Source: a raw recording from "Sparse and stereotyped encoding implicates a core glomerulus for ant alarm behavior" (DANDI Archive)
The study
The authors image odour-evoked calcium responses in the antennal lobe, the brain's first smell centre, of living clonal raider ants (Ooceraea biroi), using alarm pheromones, general odorants and paraffin oil as negative control. They ask how alarm pheromones are represented across glomeruli and how alike this is between individuals.

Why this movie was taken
It is one of many recordings across ants, odours and doses. A transgenic worker, 91-98 days into adulthood, expresses GCaMP6s in olfactory sensory neurons, whose axons end in glomeruli; brightness rises with calcium. The alarm pheromone 6-methyl-5-hepten-2-one (12%) is given from 2.3 to 7.3 s. Right antennal lobe; up is lateral, right is anterior, though the picture may be rotated or mirrored. Left panel: fluorescence, dim planes brightened. Right panel: largest rise among the planes over the first two volumes, black 0% or less to white +150%; falls are not shown, and movement or depth drift can cause speckle, patches or bright edges. Two-photon maximum projection of 8 of 33 planes, 15 µm apart, depths 35-140 µm, so depth is lost. 40 volumes, about 1.2 s apart, 0-47.18 s; 0.385 µm per pixel. Sideways movement was cancelled per plane; bleaching was not corrected.

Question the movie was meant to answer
Does fluorescence in the antennal lobe change around this odour pulse, and if so where, when and for how long?

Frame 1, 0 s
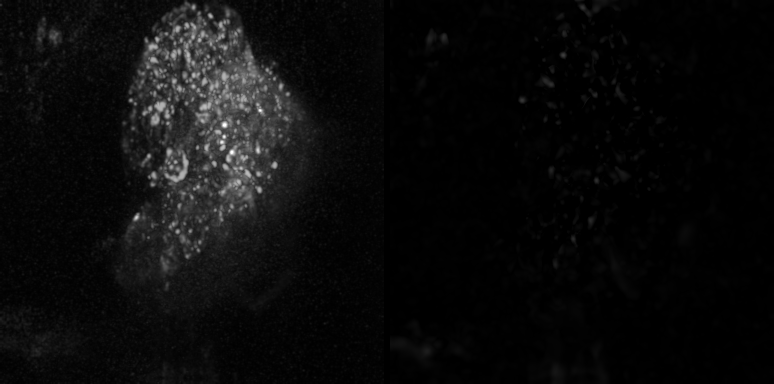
The antennal lobe is at rest, about two seconds before the nominal start of the pulse. Olfactory sensory neurons in the antenna detect odorants through receptors on their dendrites and send axons into this lobe. From work in insects generally, neurons carrying the same receptor mostly converge on one glomerulus, where they synapse with projection neurons and local interneurons; clonal raider ants have roughly 500 glomeruli (PMC11265976). An odour is therefore encoded by which glomeruli become active, how strongly and for how long. Spikes reaching the axon terminals open voltage-gated calcium channels, and GCaMP6s brightens as calcium binds, so the signal reports sensory input to the lobe rather than its output. The experiment asks which glomeruli the alarm ketone recruits.

Resting GCaMP6s fluorescence already outlines the densely innervated lobe, with many bright puncta and one curved, rim-like profile over a fainter haze. The puncta are much smaller than a typical glomerulus; they may be axon swellings or terminals, aggregated indicator, or autofluorescent granules in this old worker, so brightness alone does not indicate activity. The rise map shows only faint scattered specks and no glomerulus-sized patch. Because this volume helps define the baseline, that near-silence is partly built in, and it cannot exclude steady spontaneous firing.

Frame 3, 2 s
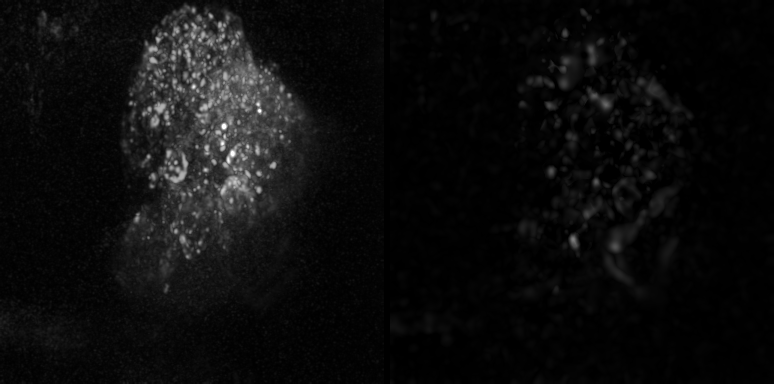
The antennal lobe is at the onset of the pulse and shows no clear glomerular response yet. Weak rises now spread across the lobe as small spots, a few blurred patches near its lateral end, and curved bands along its anterior and medial margins (if the stated orientation holds). Faint bands and a patch toward the medial side were already present before the pheromone, and that patch now gives way to a ring, while a rounded, rim-like profile becomes clearer in the fluorescence there. Rises that trace the edges of the whole lobe fit tissue shifting in depth, probably through pulsation or muscle movement, better than calcium entering axon terminals, which should light up a compact glomerulus or its outer layer and stay there.

This is also the first volume outside the baseline, so some extra change is expected. The blurred lateral patches could be the earliest sensory input, but that is unlikely, since the pulse has only just been triggered: the odour must still reach the antenna and GCaMP6s must brighten. In the same group's published set-up the switched air takes about 3 s to deliver odour (PMC11265976). A true response should strengthen in place.

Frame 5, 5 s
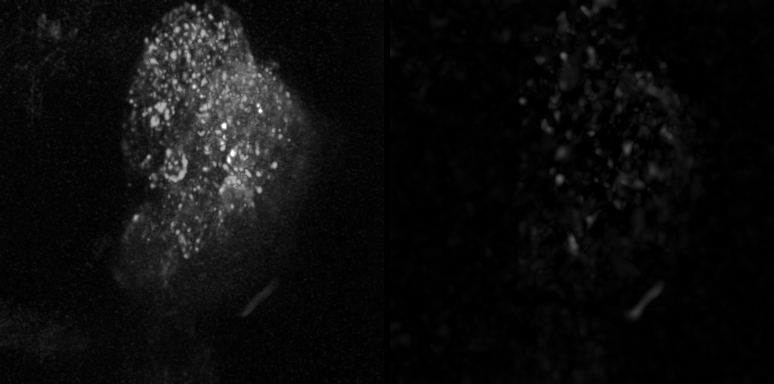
Midway through the nominal pulse, the antennal lobe still shows no clear glomerular response. The blurred lateral patches noted as possible early input have weakened rather than strengthened in place, and the ring and curved medial bands have faded within two volumes. Similar bands were present before the pulse, which supports tissue movement as their source. One small elongated spot in the medial lobe stays raised at the same site, but it was already raised at pulse onset and is too small to represent a filled glomerulus.

The most obvious new feature is a thin rod beyond the medial-anterior margin, which appears abruptly in both fluorescence and the rise map, then dims slightly. Its shape and position outside the lobe suggest a trachea, fibre or other tissue shifting into an imaged plane, although a nerve bundle cannot be excluded.

The receptor neurons may simply not have met the ketone yet, because odour delivery in the same group's set-up lags its trigger by about 3 s (PMC11265976). They could also be responding weakly, or in glomeruli between the displayed planes.

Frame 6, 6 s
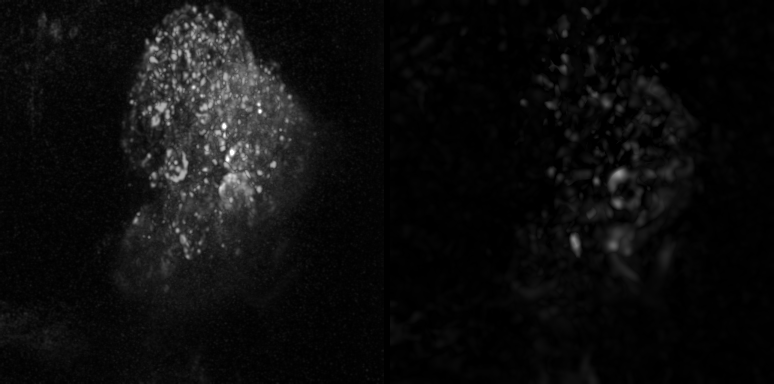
The antennal lobe still shows no response that can be confidently assigned to the alarm ketone, late in the nominal pulse, but one candidate site deserves watching. A ring of raised GCaMP6s signal, roughly glomerulus-sized, appears in the medial half of the lobe, where the fluorescence shows a rounded profile more clearly. A diffuse patch medial to it also brightens, and the small elongated spot strengthens in place.

A ring need not rule out calcium: in honeybees, receptor axons from one sensillum type branch mainly in the outer regions of glomeruli (PMC4148592), so an active glomerulus could look like a rim.

Even so, movement remains the likelier cause. A medial ring was also present at pulse onset and had faded by mid-pulse, and the rod outside the lobe vanishes just as this one appears, as if the tissue had moved back in depth. Steady receptor input should persist while odour continues, then decay smoothly afterwards.

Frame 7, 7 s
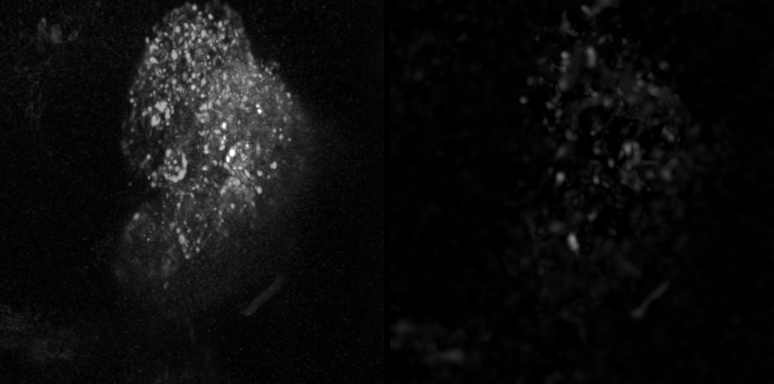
As the nominal pulse ends, one site in the antennal lobe begins to rise, though it is still too small to call a glomerular response. A small hook just lateral to the lost ring, faint in the previous volume, has strengthened in place, and GCaMP6s fluorescence there is now about 15% above its resting level, more than its earlier wobble. If calcium is entering receptor terminals, the hook should keep building for several seconds, because odour probably reaches and leaves the antenna about 3 s after the valve is triggered (as in the same group's published set-up, PMC11265976).

The medial ring, by contrast, has collapsed within about one volume, leaving only a faint remnant, and the diffuse patch medial to it has gone too. Receptor terminals could adapt or be inhibited by local interneurons, but GCaMP6s usually dims more gradually after sustained input.

The rod beyond the medial-anterior margin returns just as the ring disappears, reversing the previous exchange, and faint patches rise outside the lobe on the posterior-medial side. Such see-sawing between lobe and surrounding tissue strengthens the case for depth movement, probably pulsation or muscle. The elongated medial spot stays raised without a clear change.

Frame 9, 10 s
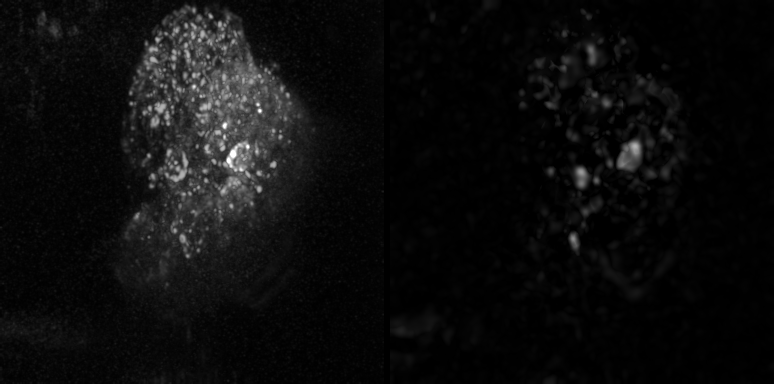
The antennal lobe now shows its first convincing glomerular response. The hook that had begun to strengthen at about 7 s closes into a ring, then fills into a compact, glomerulus-sized patch over two volumes. GCaMP6s fluorescence also brightens there along a rounded rim, reaching about 40% above rest, as expected if calcium is entering receptor axon terminals throughout one glomerulus. A smaller patch posterior-medial to it appears about a second after nominal offset and strengthens in place, possibly a second glomerulus.

The main patch builds both while the rod outside the lobe is visible and after it fades, so depth movement does not explain it well, though it may alter its outline. Its growth past the nominal end of the pulse is best read as an odour response with a delay rather than an off-response: the rise began before that end, and in the same group's set-up odour delivery lags the trigger by about 3 s (PMC11265976). Slow indicator kinetics add further lag. The elongated medial spot barely changes, which weakens its case as odour-driven.

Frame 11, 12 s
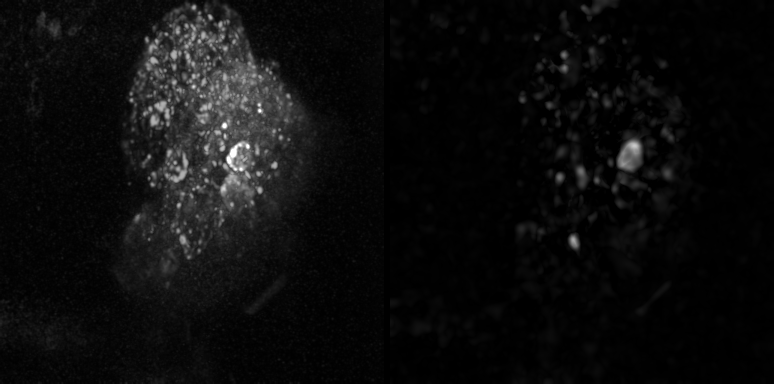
The main glomerulus is still gaining calcium signal almost five seconds after the pulse nominally ended, so its receptor axons are probably still being driven. The rise pauses for one volume and then climbs again, from about 40% to about 50% above resting fluorescence. The raised patch keeps its place and spreads over more of the same profile, while GCaMP6s fluorescence forms a brighter, more complete rim. The rod outside the lobe flares and fades in the meantime without moving the patch, which further supports calcium over depth movement.

The smaller posterior-medial patch instead fades steadily over the same two volumes. If it is a second glomerulus, its input was weaker and briefer, perhaps because its receptor binds the ketone less tightly or because local inhibition acts there. A small depth shift could also have dimmed it, so it is not a secure second glomerulus.

The slow climb argues against a brief off-response in the main glomerulus, but lingering odour and prolonged receptor firing remain indistinguishable here.

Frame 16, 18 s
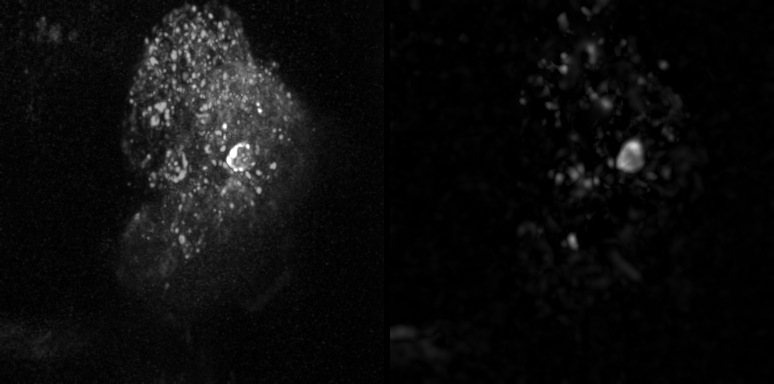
The main glomerulus reaches its highest level at about 13 s and then settles into a plateau, still raised nearly eleven seconds after the nominal end of the pulse. Its fluorescence peaks about two-thirds above rest, then varies between roughly 55% and 70% without a clear decay. GCaMP6s alone usually dims within a few seconds once calcium falls, so the indicator cannot easily explain such a plateau. Receptor axons are probably still firing on lingering ketone, or keeping calcium high after it has gone; this movie cannot separate the two.

The patch alternates between an open ring and a more filled shape from volume to volume without losing its place. That is probably a changing depth slice through a glomerulus with a brighter outer layer rather than a series of biological steps. The elongated medial spot nearly vanishes as the rod outside the lobe flares, then returns, marking it as movement-sensitive, while the glomerulus stays bright throughout. A lasting local depth shift remains possible but less likely. Faint spots posterior to it only flicker, and no second glomerulus is convincingly recruited.

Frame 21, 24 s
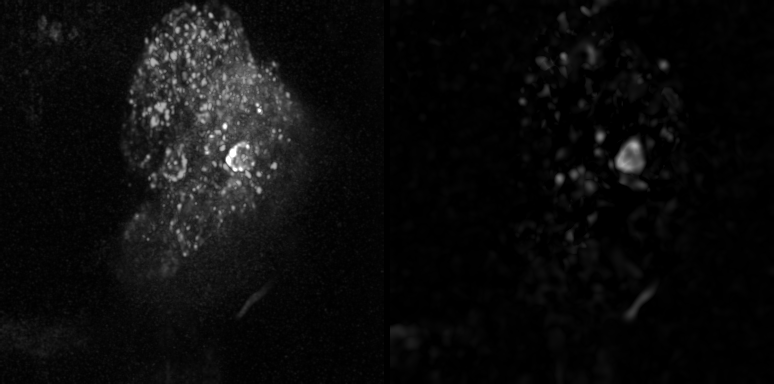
The main glomerulus still holds its calcium signal almost 17 seconds after the pulse nominally ended, with at most a slight dimming that is no larger than its flicker between volumes. Bleaching would lower the signal, so it cannot create this plateau. The receptor axons therefore still seem to have raised calcium, through lingering ketone or prolonged firing. The raised area keeps a bright margin and paler centre throughout, consistent with dense axon terminals in the outer layer.

The elongated medial spot is bright when the rod outside the lobe is faint, nearly vanishes, then returns about five seconds later along with much of the same speckle, so the tissue probably cycles through similar depths. The glomerulus hardly changes through that cycle, although a slow lasting drift is not excluded.

A small spot posterior-lateral to it flares and then persists more weakly, and a faint crescent appears along its medial edge. Both are too small or too recent to count as recruited glomeruli.

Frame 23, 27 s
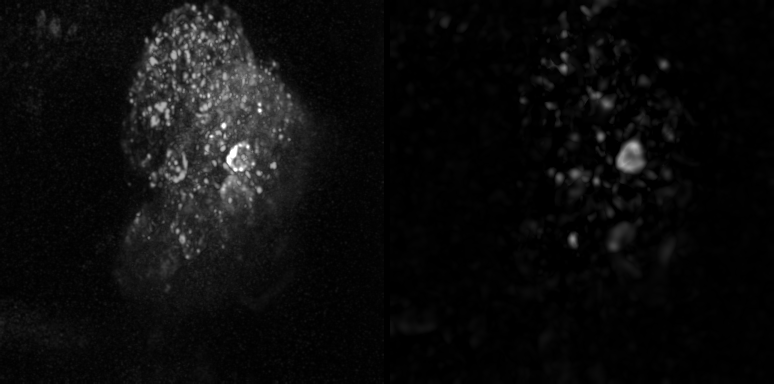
The main glomerulus still holds its calcium signal nearly 20 seconds after the nominal end of the pulse, with its bright margin and paler centre unchanged beyond flicker. Its receptor axons have therefore probably not returned to rest, although continued firing on residual ketone and slow calcium clearance remain indistinguishable.

The faint crescent along its medial edge is gone by the next volume, too briefly for a recruited glomerulus. The tissue around it is probably cycling in depth again: the elongated medial spot and a diffuse patch beside it return while the rod is still visible, then remain as the rod fades almost completely.

A similar combination accompanied the transient ring at 6 s, when this glomerulus showed at most a faint hook. If the depths match, its brightness now reflects raised calcium rather than position. A rounded neighbour on its medial side is clearer in GCaMP6s fluorescence but lacks a matching compact rise, so the response still appears confined to one glomerulus.

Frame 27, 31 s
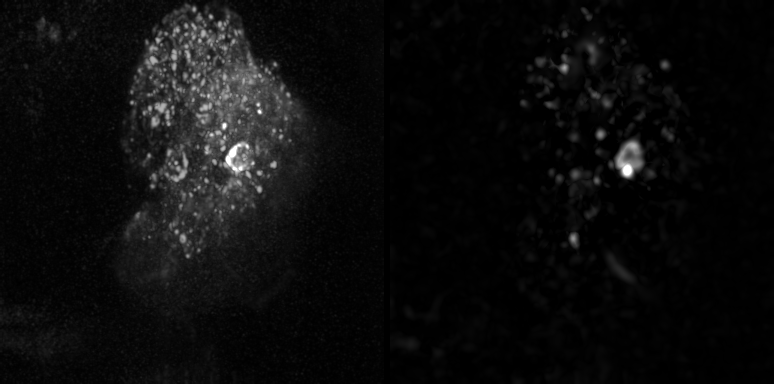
A small site on the medial edge of the main glomerulus now undergoes an abrupt rise. It is absent at 28 s, is already at the top of the rise scale at its centre by 29 s, and then widens over the next two volumes to about 3-4 µm across while staying in place. The diffuse medial patch returns, fades and disappears meanwhile, so cyclic depth movement does not explain the spot well. Fluorescence at the same place brightens only modestly, so the large relative rise may come from a plane that was dim there at rest, where a small addition counts heavily.

If this is calcium, the spot is too compact for a whole glomerulus of the main one's size, roughly 10 by 13 µm. It could be a few axon swellings, a very small neighbouring glomerulus or a damaged terminal losing calcium control. A bright granule shifting into a plane remains possible. Starting over 21 seconds after the pulse nominally ended, it is probably spontaneous rather than odour-driven, though a very late response cannot be excluded.

The main glomerulus keeps its raised rim but looks slightly dimmer, with a darker centre. This may be the start of calcium decay, but it has shown similar open rings before.

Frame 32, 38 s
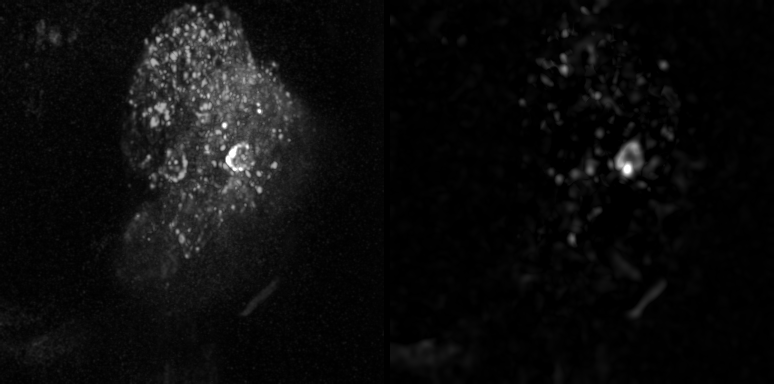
The small site on the medial edge of the main glomerulus passes its maximum. It stays at the ceiling of the rise scale, which hides its true course, but the clipped area is largest at about 33 s and nearly halves by 38 s, and GCaMP6s fluorescence there is brightest at 33-35 s and then falls back toward its earlier range. A single short spike burst should have faded sooner, so this looks more like calcium held for several seconds in a few axon swellings, perhaps a stressed terminal, or a granule drifting through a plane. The rod outside the lobe flares only in the last volume, after the decline has begun.

The main glomerulus also keeps its raised rim, now about 30 seconds after the pulse nominally ended, but it is drifting slowly down. It dips at 34 s, recovers by 36 s and dips again, and its average over this stretch is about a fifth below that at 13-23 s. Bleaching may account for part of this. Such slow loss favours lingering ketone or prolonged calcium elevation, though a lasting local shift in depth cannot be excluded. No other glomerulus is convincingly recruited.

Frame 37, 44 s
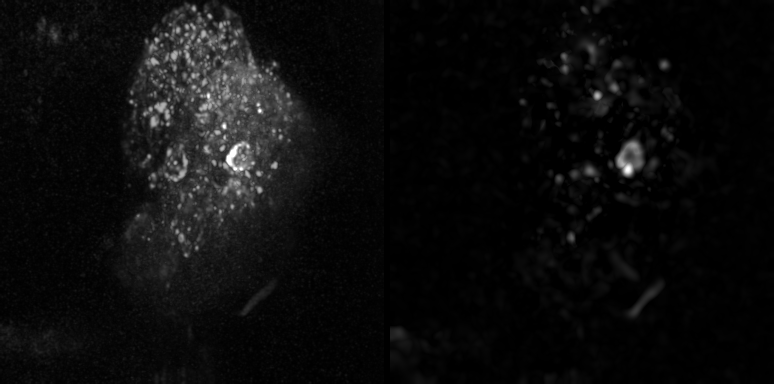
The small site on the medial edge of the main glomerulus keeps losing signal, 10 to 15 seconds after it flared. Its centre still sits close to the top of the scale, but the brightest area shrinks unevenly to about a third of its size at 39 s. The rod outside the lobe vanishes and returns during this decline without the site recovering fully, so cyclic depth movement alone does not explain it. Slow calcium clearance from a few axon swellings is plausible, but a drifting granule could also produce it.

The main glomerulus also declines, more gently: its raised rim and paler centre persist nearly 37 seconds after the pulse nominally ended, but from 40 s its rise is about a third smaller than at 13-23 s. Lobe-wide fluorescence has fallen by only about 6%, so bleaching probably explains part of this and falling calcium the rest. The two signals began more than 20 seconds apart, so they probably have at least partly separate causes.

In the lateral half of the lobe, one punctum strengthens by 40 s and stays raised, and faint diffuse patches appear around it. These could be late spontaneous activity or slow tissue drift; none forms a compact glomerulus-sized response.

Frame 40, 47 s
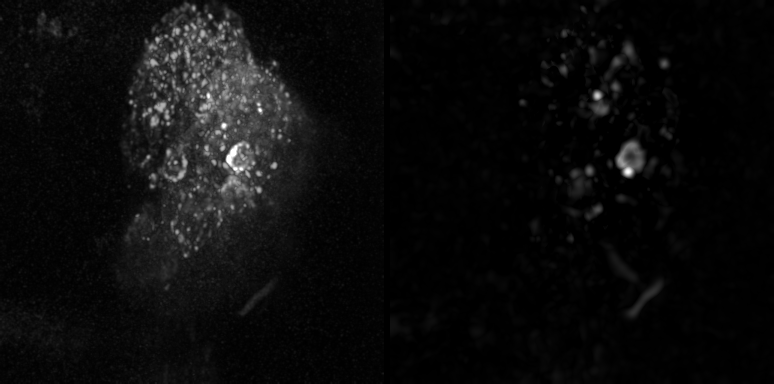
The main glomerulus ends the recording with its calcium signal still raised, almost 40 seconds after the pulse nominally ended, but weaker than at its plateau. Its fluorescence is still about a third above rest before any allowance for bleaching, with a bright rim and paler centre that persist while the rod outside the lobe fades and returns. Its receptor axons have therefore probably not come fully back to rest. Without a return to baseline, lingering ketone and prolonged calcium elevation cannot be separated.

The small site on its medial edge brightens briefly at 45 s, then is smaller and dimmer in the last two volumes than at any time since its onset, though still intense. Slow calcium clearance fits, as does a granule leaving the plane.

The lateral punctum stays raised, and the haze medial to it gathers into a small patch, perhaps late activity or drift. Fainter medial patches come and go within a volume.

Overall, one glomerulus responds convincingly, starting at 6-7 s and outlasting the movie. The ketone is the likely cause: in a second ketone trial of this ant the same profile brightens with similar timing and also stays raised, whereas in a trial with another alarm compound it does not brighten.

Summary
Each olfactory sensory neuron detects odorants in the antenna and sends its axon to a glomerulus in the antennal lobe. Spikes open calcium channels in its terminals, and GCaMP6s reports that calcium, so the movie shows input to the lobe rather than its output. At rest (0 s), the lobe is outlined by punctate fluorescence. During most of the nominal pulse, rises are weak and shifting; a medial ring at 6 s collapses by 7 s while the rod outside the lobe reappears, which fits depth movement. A different site, lateral to that ring, shows a faint hook at 6-7 s, becomes a compact, glomerulus-sized patch (about 10 by 13 µm) by about 10 s and peaks near 13 s. Its rim also brightens in fluorescence. It holds a fluctuating plateau to about 25 s, then declines slowly but stays raised to 47 s, with a weaker centre. A tiny site on its medial edge flares abruptly at 29 s, is strongest at about 33-35 s, and is smaller and dimmer, though still intense, at the end.

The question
Yes, in one place. Fluorescence rises convincingly in one glomerulus on the anterior side of the lobe, about midway between its lateral and medial ends. The rise begins as a hook late in the nominal pulse (6-7 s), is clear by about 10 s and lasts beyond 47 s. The frames at 18, 31 and 47 s show it; the frame at 6 s shows a neighbouring transient ring instead. The late start fits odour delivery, which lags the trigger by about 3 s in the same group's published set-up (PMC11265976). The ketone is the likely cause: a second ketone trial of this ant gives a similar rise in the same profile, whereas its 4-methyl-3-hexanol trial drives a different glomerulus and leaves this one flat. That also argues against depth drift, though this ant's paraffin-oil trial was not available. No other glomerulus is convincingly recruited, in line with the sparse alarm-pheromone responses known in this species (PMC11265976), but weak responses, decreases and unshown planes could be missed. The duration is only a lower limit.

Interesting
First, the glomerulus stays active for almost 40 s after the nominal pulse, with its rise about a third smaller by the end, partly through bleaching. Lingering ketone, prolonged receptor firing or slow calcium clearance could explain this; in fruit flies, calcium in receptor axons can outlast the odour (PMC5960692). The indicator alone is unlikely, because in the 4-methyl-3-hexanol trial a much stronger response in this ant fell close to baseline by 47 s. A sustained alarm signal is a speculative function. I am fairly sure of the persistence, but not of its cause. Longer recordings, odour measurement at the antenna and antennal electrophysiology would help.

Second, the active glomerulus often has a bright rim and weaker centre. Receptor terminals may be concentrated in its outer layer, as in honeybees (PMC4148592). I am moderately confident, since depth changes and the maximum projection also affect shape. Finely spaced planes and labelled axons with synaptic markers would test it.

Third, the tiny site flares over 21 s after the pulse while the glomerulus beside it keeps its rim. It could be a few axon swellings, a stressed terminal or a shifted granule. My confidence in a calcium event is low, because fluorescence there changes far less than the rise map suggests. Repeated trials, faster single-plane imaging and a calcium-insensitive second fluorophore could distinguish these.

